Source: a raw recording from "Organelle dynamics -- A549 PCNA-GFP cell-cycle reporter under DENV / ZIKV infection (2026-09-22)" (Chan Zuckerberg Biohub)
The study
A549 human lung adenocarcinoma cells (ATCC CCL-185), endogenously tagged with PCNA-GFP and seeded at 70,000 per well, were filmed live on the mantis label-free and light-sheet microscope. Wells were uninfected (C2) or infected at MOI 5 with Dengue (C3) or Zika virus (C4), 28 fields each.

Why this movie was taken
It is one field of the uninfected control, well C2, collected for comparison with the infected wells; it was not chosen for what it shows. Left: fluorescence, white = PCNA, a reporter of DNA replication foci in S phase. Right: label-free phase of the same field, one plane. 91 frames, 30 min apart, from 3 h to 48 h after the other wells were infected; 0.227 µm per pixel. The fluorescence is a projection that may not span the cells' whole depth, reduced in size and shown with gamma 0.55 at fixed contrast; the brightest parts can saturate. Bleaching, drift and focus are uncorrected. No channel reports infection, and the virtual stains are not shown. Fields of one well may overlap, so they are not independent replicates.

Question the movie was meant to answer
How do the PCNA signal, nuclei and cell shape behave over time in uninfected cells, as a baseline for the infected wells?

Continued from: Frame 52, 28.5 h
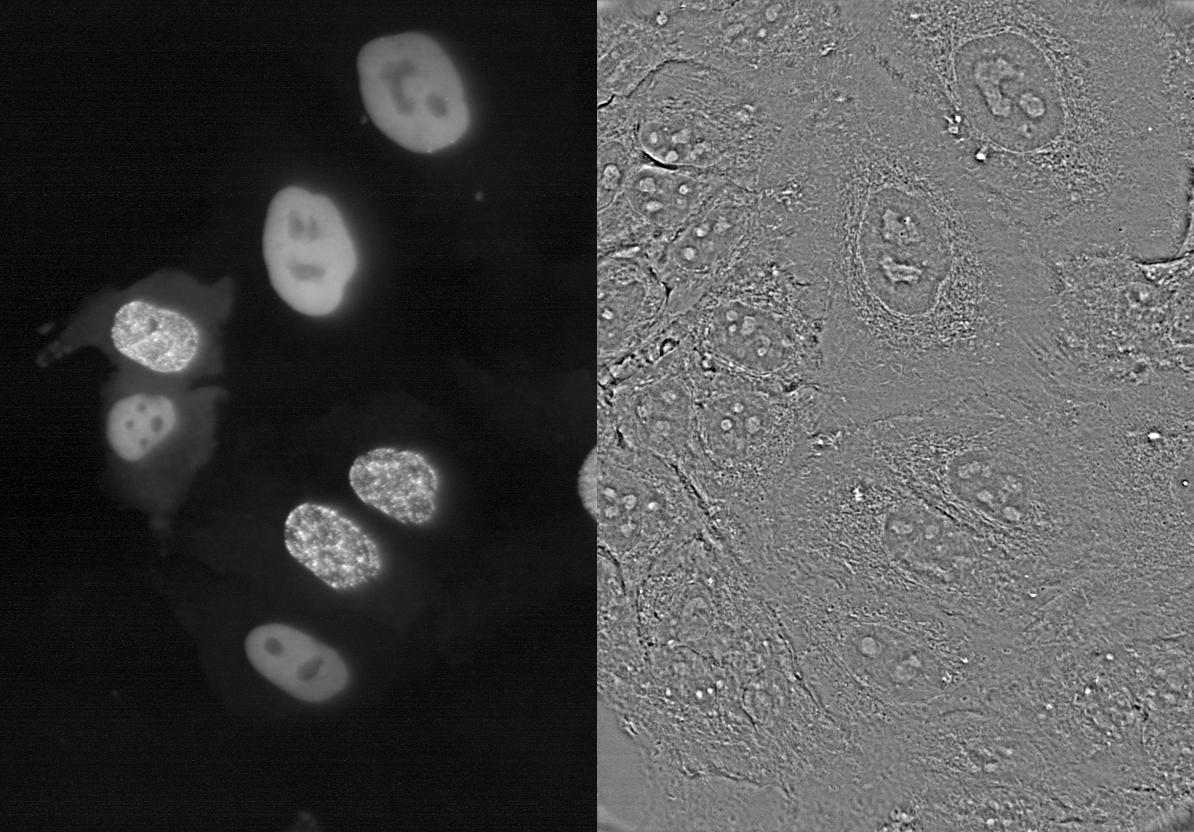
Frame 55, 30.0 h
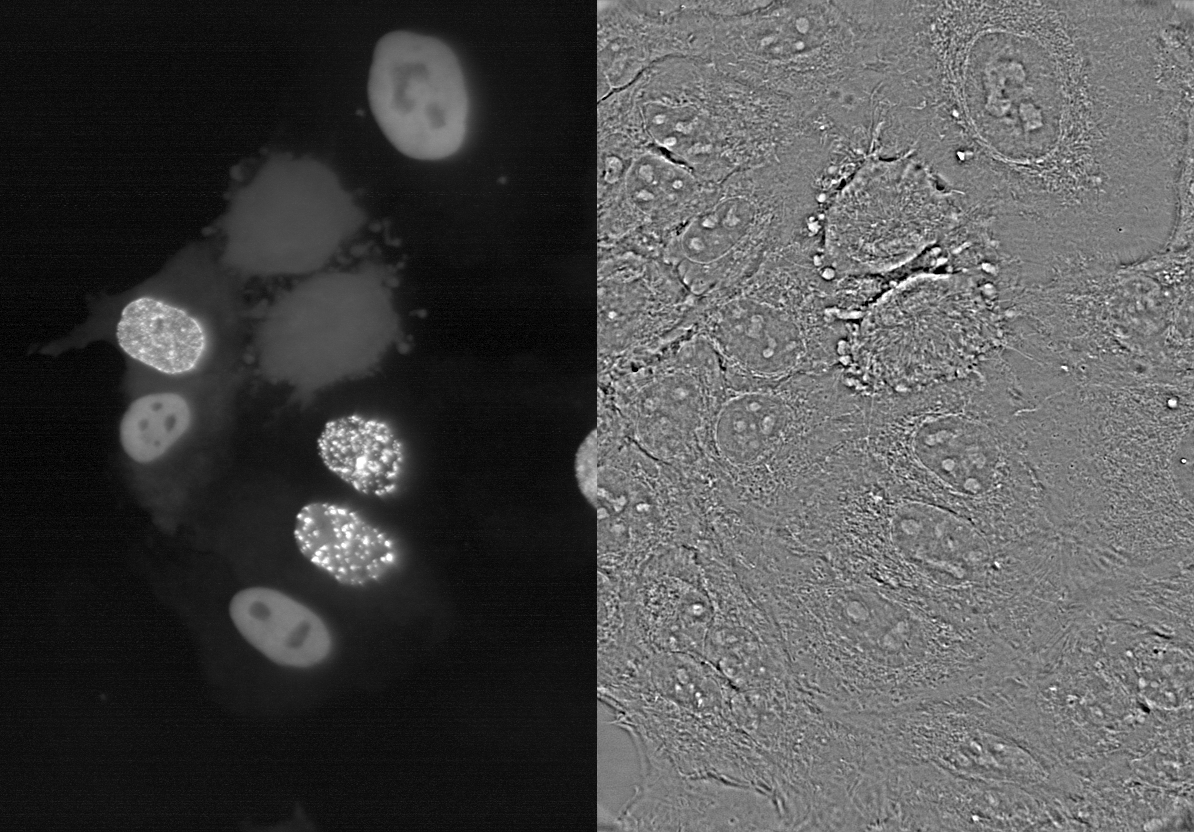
The central large cell divides, completing a cycle this movie followed from G1. At 29.0 h its nucleus, still excluding PCNA from the nucleoli, has turned and become compact and indented as the cell draws in. By 29.5 h the envelope is gone: PCNA fills a rounded cell held by retraction fibres, except for the metaphase plate, a short dark bar across its long axis. By 30.0 h two blebbing daughters lie on either side of that plane, with no clear nuclear PCNA yet. G2 lasted roughly 2 to 2.5 h, so the slow S phase was not followed by a long G2 arrest. The upper large cell remains in G2 with an intact nucleus.

The pair born at 10.5 h reaches late S phase: foci coarsen and thin out, and the lower sister, which started first, is again ahead, its nucleoplasm refilling as clamps probably unload. Their offset has thus survived 14 h of replication.

The replicating sister of the compact pair keeps its bright nuclear rim, consistent with mid S; the other sister and the lowest cell still lack foci.

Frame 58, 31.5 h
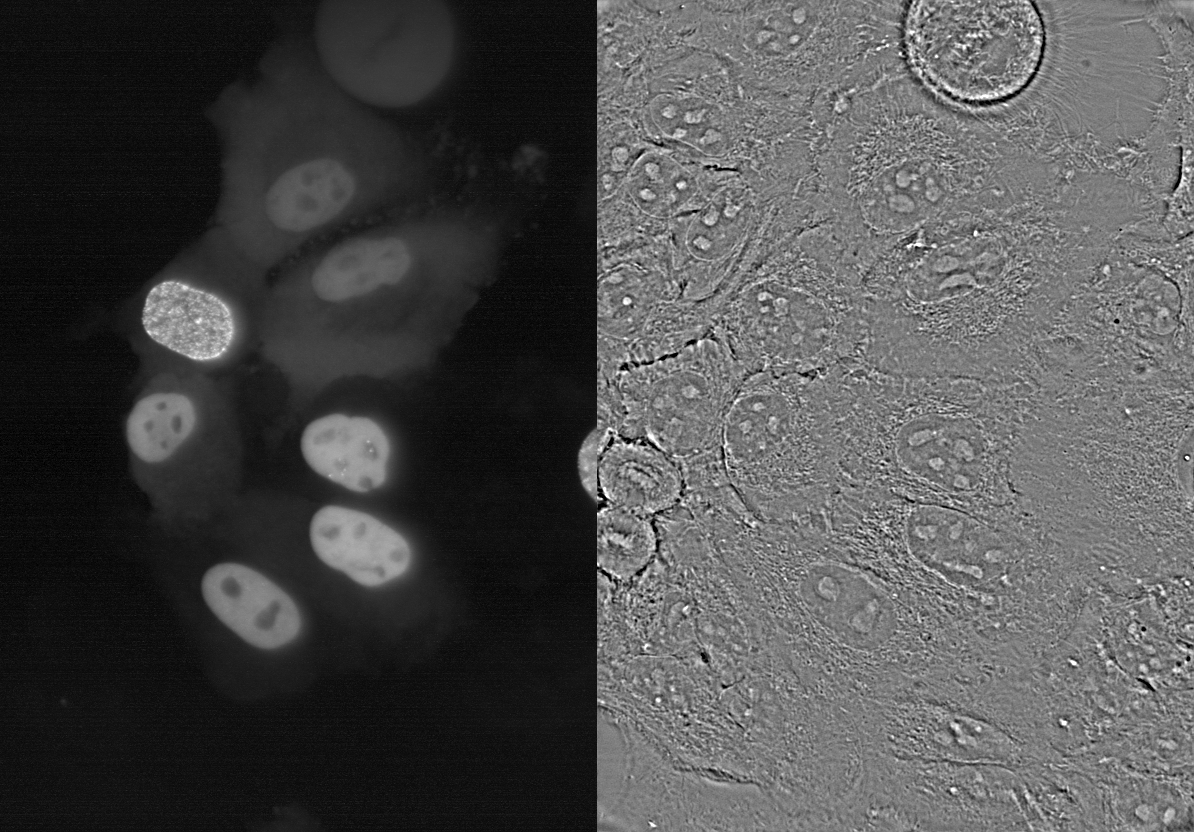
The second large cell now enters mitosis. At 30.5 h its nucleus is intact with clear nucleoli; by 31.0 h it is rounder and the PCNA-free nucleolar gaps have nearly gone, as expected when nucleoli disassemble in prophase. By 31.5 h the envelope has broken down: dilute PCNA fills a rounded cell on retraction fibres, with a thin dark bar that is probably the metaphase plate. G2 lasted roughly 3 to 3.5 h, so this cell now trails the central one by about 2 h.

The pair born at 10.5 h finishes S phase, each nucleus switching from coarse foci to nearly even PCNA within 30 min: the lower by 30.5 h, the upper by 31.0 h, with a few puncta left. Their S phase took about 14 to 14.5 h, matching the large cells although their nuclei are smaller, which weakens large genomes as the explanation.

The newborn daughters of the central cell re-import PCNA by 30.5 h, show nucleoli by 31.0 h and flatten. At the edge, a PCNA-poor cell gathers its chromosomes into a plate at 31.0 h and is two round bodies, each with a chromosome mass, at 31.5 h: it has divided.

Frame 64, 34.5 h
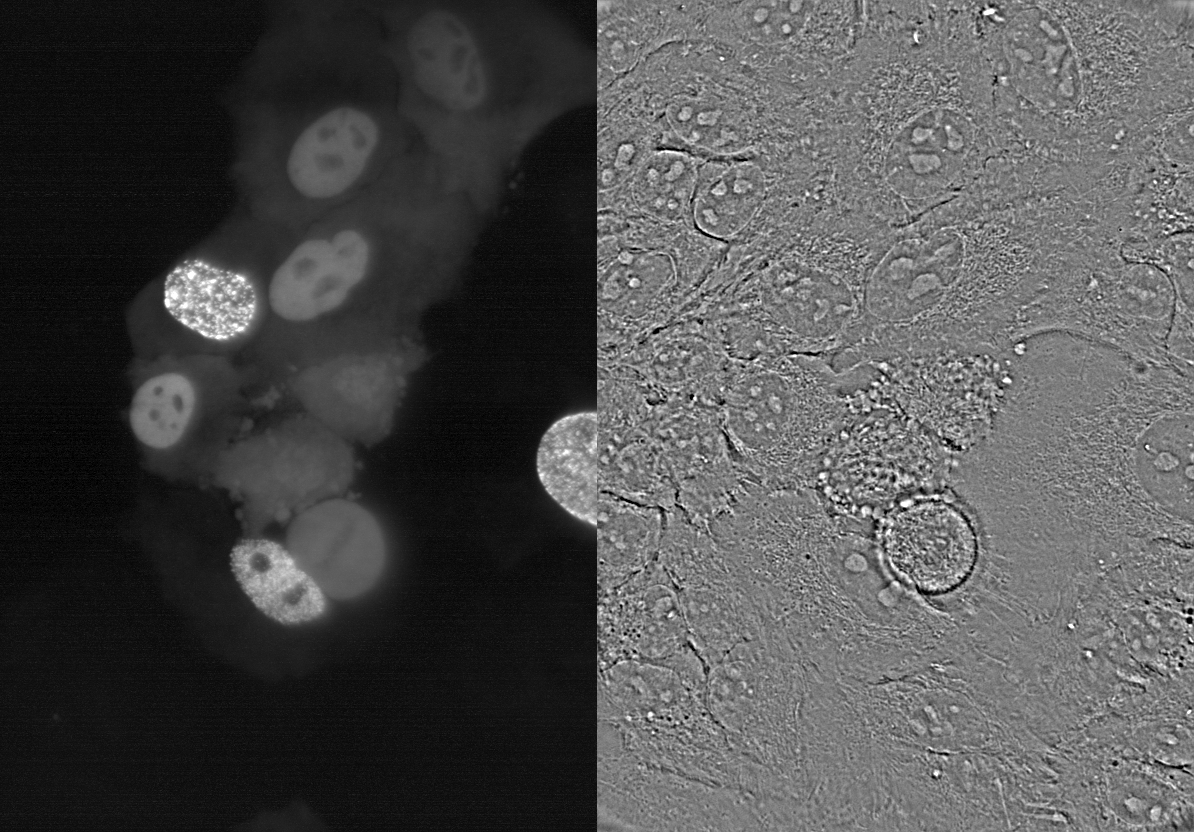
The sisters born at 10.5 h both reach mitosis, but in reversed order. The upper one, last to finish S phase, loses its nuclear envelope first: by 33.5 h PCNA floods a cell that is still angular, with irregular dark patches that are probably condensing chromosomes. It is round by 34.0 h and two blebbing daughters by 34.5 h. The lower sister, intact at 34.0 h, is round with a dark metaphase plate by 34.5 h. Their whole cycles thus took about 23.5 to 24.5 h, with G2 about 2 to 2.5 h against 3.5 to 4 h, so mitotic entry is evidently timed partly independently of the end of S phase.

The lowest cell switches from even PCNA to dense foci between 31.5 and 32.0 h, which excludes the G2 arrest I left open, barring re-replication: it spent at least 24 h in G1 or quiescence.

The second large cell has divided by 32.0 h, and a visible daughter has a PCNA-filled nucleus by 33.0 h. In the compact pair, the replicating sister's foci coarsen toward late S; the other still has none at least 31 h after birth.

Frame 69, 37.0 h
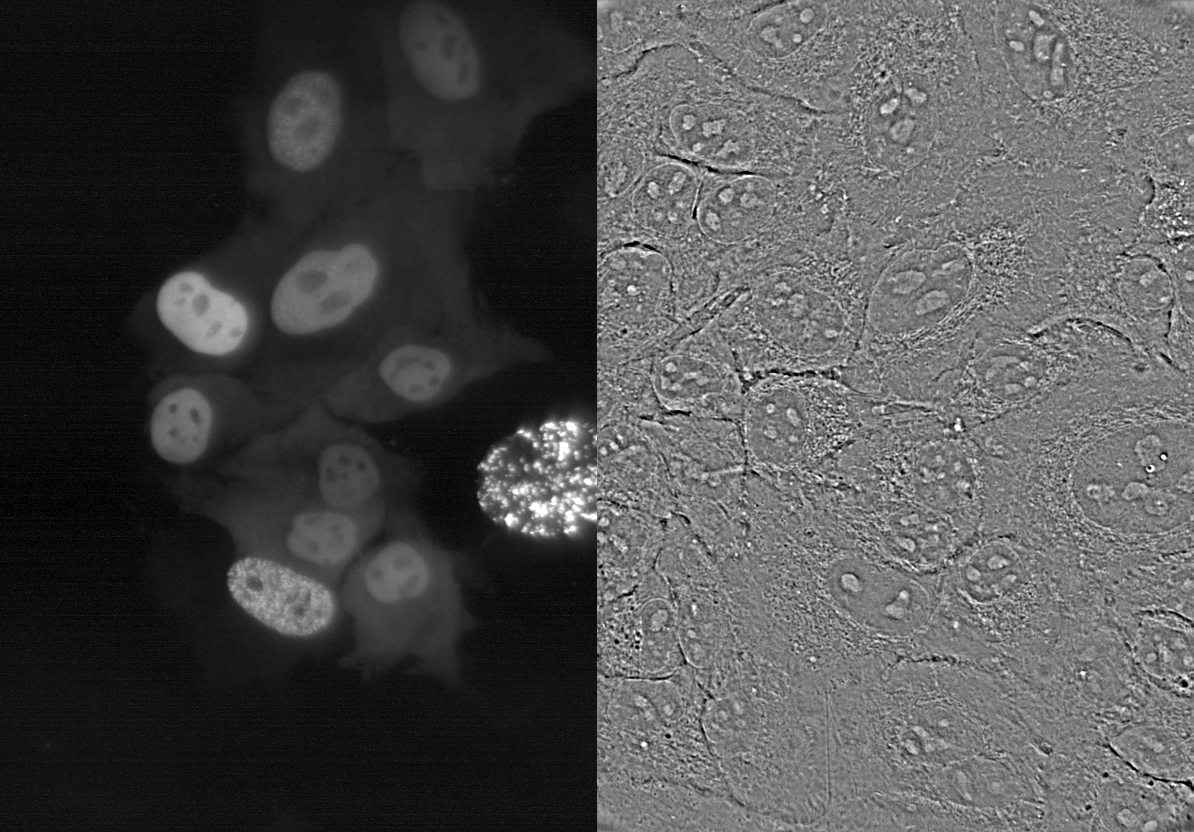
The replicating sister of the compact pair finishes S phase and enters G2. Its PCNA foci become larger and sparser at 35.0 to 35.5 h, shrink to scattered puncta in a refilled nucleoplasm by 36.0 h, and are gone by 36.5 h. Its S phase took about 15 h, like the four cells timed before, although its G1 was far longer than theirs can be shown to be. Its sister still shows no foci.

The lower of the sisters born at 10.5 h divides by 35.0 h, making four newborn cells from the two mitoses. PCNA returns to the nuclei of the first pair around 35.0 h and the second by 35.5 h, then nucleoli reappear as the cells flatten, so the stagger in mitosis carries into G1.

A very large nucleus entering view, in a thinly spread cell, goes from dense to coarse, intense foci with dark nucleoplasm between them, suggesting late S; its size hints at polyploidy.

The upper daughter of the central cell, born at 30 h, becomes mottled at 37.0 h, probably starting S after a G1 of only about 7 h, close to that of the pair born at 10.5 h. The lowest cell keeps its fine foci.

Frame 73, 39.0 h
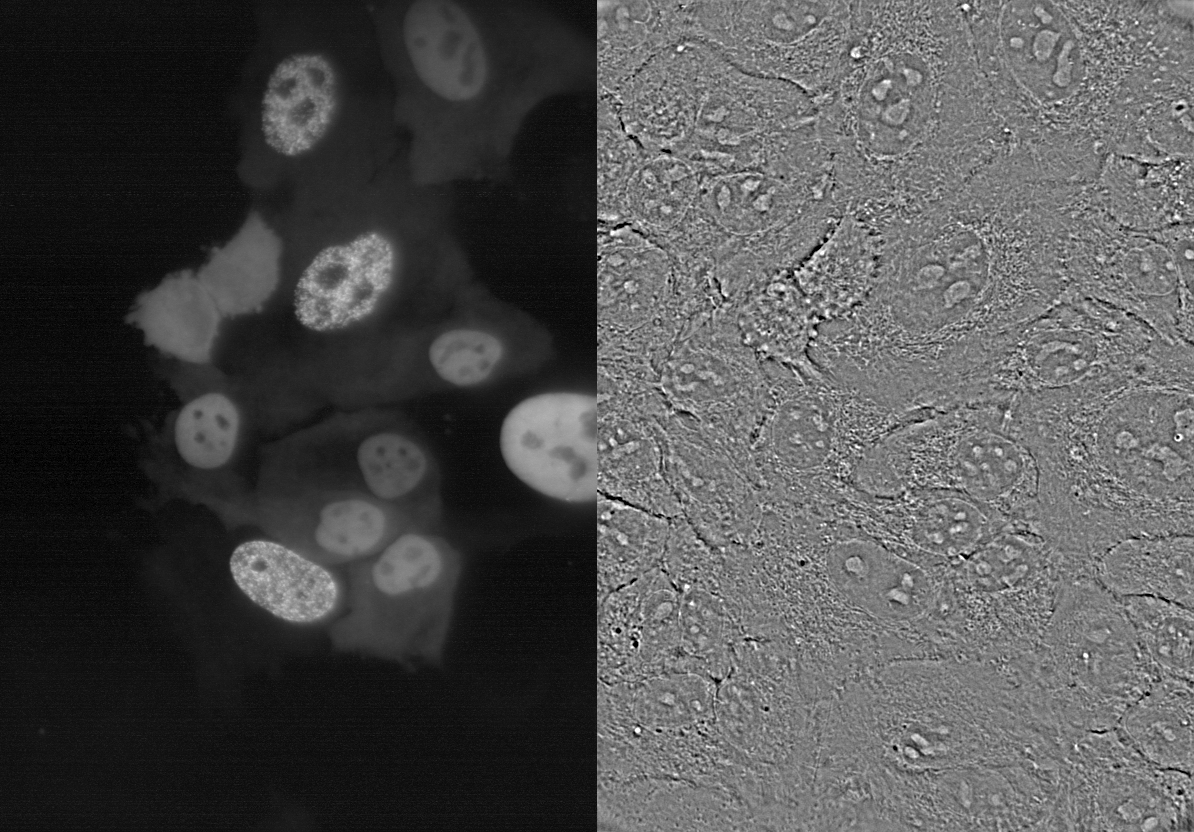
The daughters of the central large cell, born at 30 h, are now both in S phase. The upper one, mottled at 37.0 h, is full of foci by 37.5 h; the large central nucleus is even at 37.0 h and loaded with many foci by 37.5 h, which then crowd the nucleoplasm around clear nucleoli. Their G1 lasted about 7 to 7.5 h and they started within 30 min of each other, so these sisters share S-entry timing closely, as the pair born at 10.5 h did. The compact pair is the exception: one sister still shows no foci.

That pair's faster sister now divides. Its nucleus is intact at 38.0 h, a metaphase plate crosses the PCNA-filled, rounded cell at 38.5 h, and two blebbing daughters appear by 39.0 h. G2 lasted about 2 h and, since the cell was already born at 3 h, its whole cycle took at least 35 h.

The very large nucleus goes from intense foci to even PCNA with residual puncta within 30 min, confirming late S; it is now in G2. The lowest cell keeps replicating; the recent newborns show no foci, consistent with G1.

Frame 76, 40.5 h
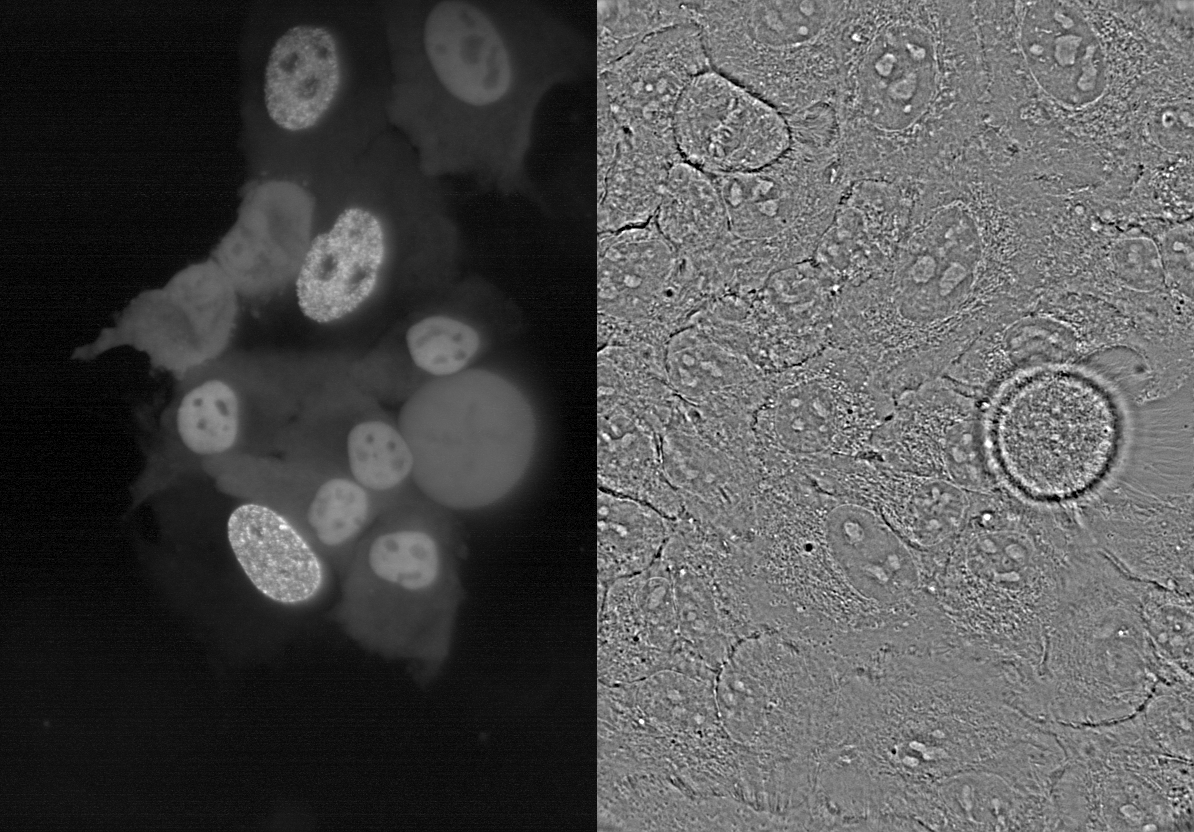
The very large cell enters mitosis, about 2 to 2.5 h after its PCNA became nearly even. Its nucleus still excludes PCNA from nucleoli at 39.5 h. By 40.0 h the envelope has failed and PCNA floods a broad cell that is still spread; by 40.5 h that cell has pulled into a tall sphere trailing retraction fibres. Envelope breakdown thus preceded full rounding, which probably depends on cortical actomyosin tension and loosened adhesions. Instead of one straight plate, faint dark lines meet inside the sphere. Its size fits the suggested polyploidy without proving it.

The daughters born by 39.0 h spread and extend a process, while faint nuclei emerge against PCNA-rich cytoplasm, consistent with ongoing re-import.

Two PCNA-poor neighbours also divide: one shows two separated chromosome masses at 40.0 h, the picture of anaphase, and another is rounded around a chromosome plate at 40.5 h.

Three nuclei continue replicating, the lowest with brighter rim foci, suggesting mid S. The four earlier newborns still lack foci.

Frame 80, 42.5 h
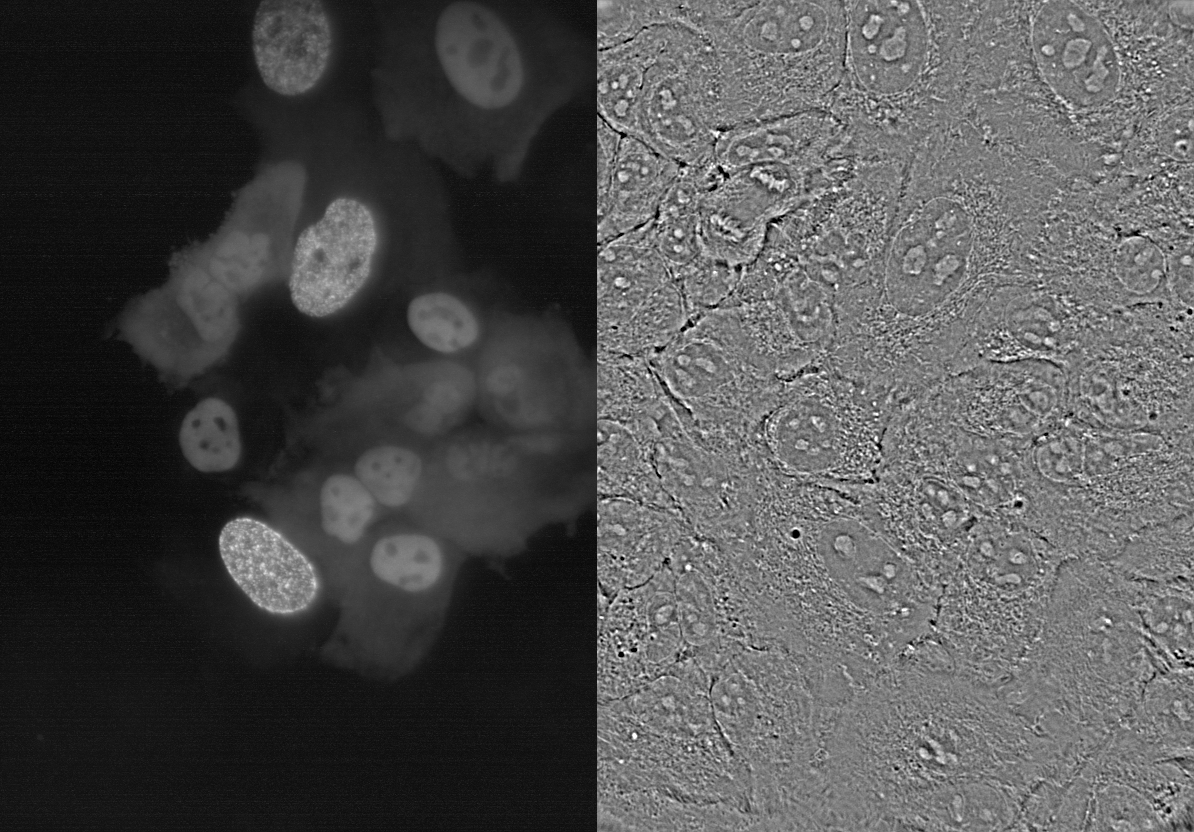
The very large cell undergoes a tripolar division. The sphere seen at 40.5 h has become three rounded, PCNA-filled bodies by 41.0 h, meeting at a three-way junction. The dark lines that met inside the sphere were therefore probably arms of a multi-branched metaphase plate. Extra centrosomes pulling chromosomes toward three poles would explain this, and the large nucleus makes prior genome doubling plausible, though neither is labelled. The three cells flatten from 41.5 h, and PCNA returns to dim, irregular nuclei; by 42.5 h the lower one looks lobed or fragmented, as expected if chromosomes were unevenly shared. Aneuploidy is likely but not measured, and separation may yet fail.

The daughters born by 39.0 h still hold much cytoplasmic PCNA after 3.5 h, a slower recovery than in the first division.

A PCNA-poor cell lines up a plate at 42.0 h and has two separated chromosome masses by 42.5 h, indicating anaphase. The three replicating nuclei remain in S phase, the lowest with its bright rim.

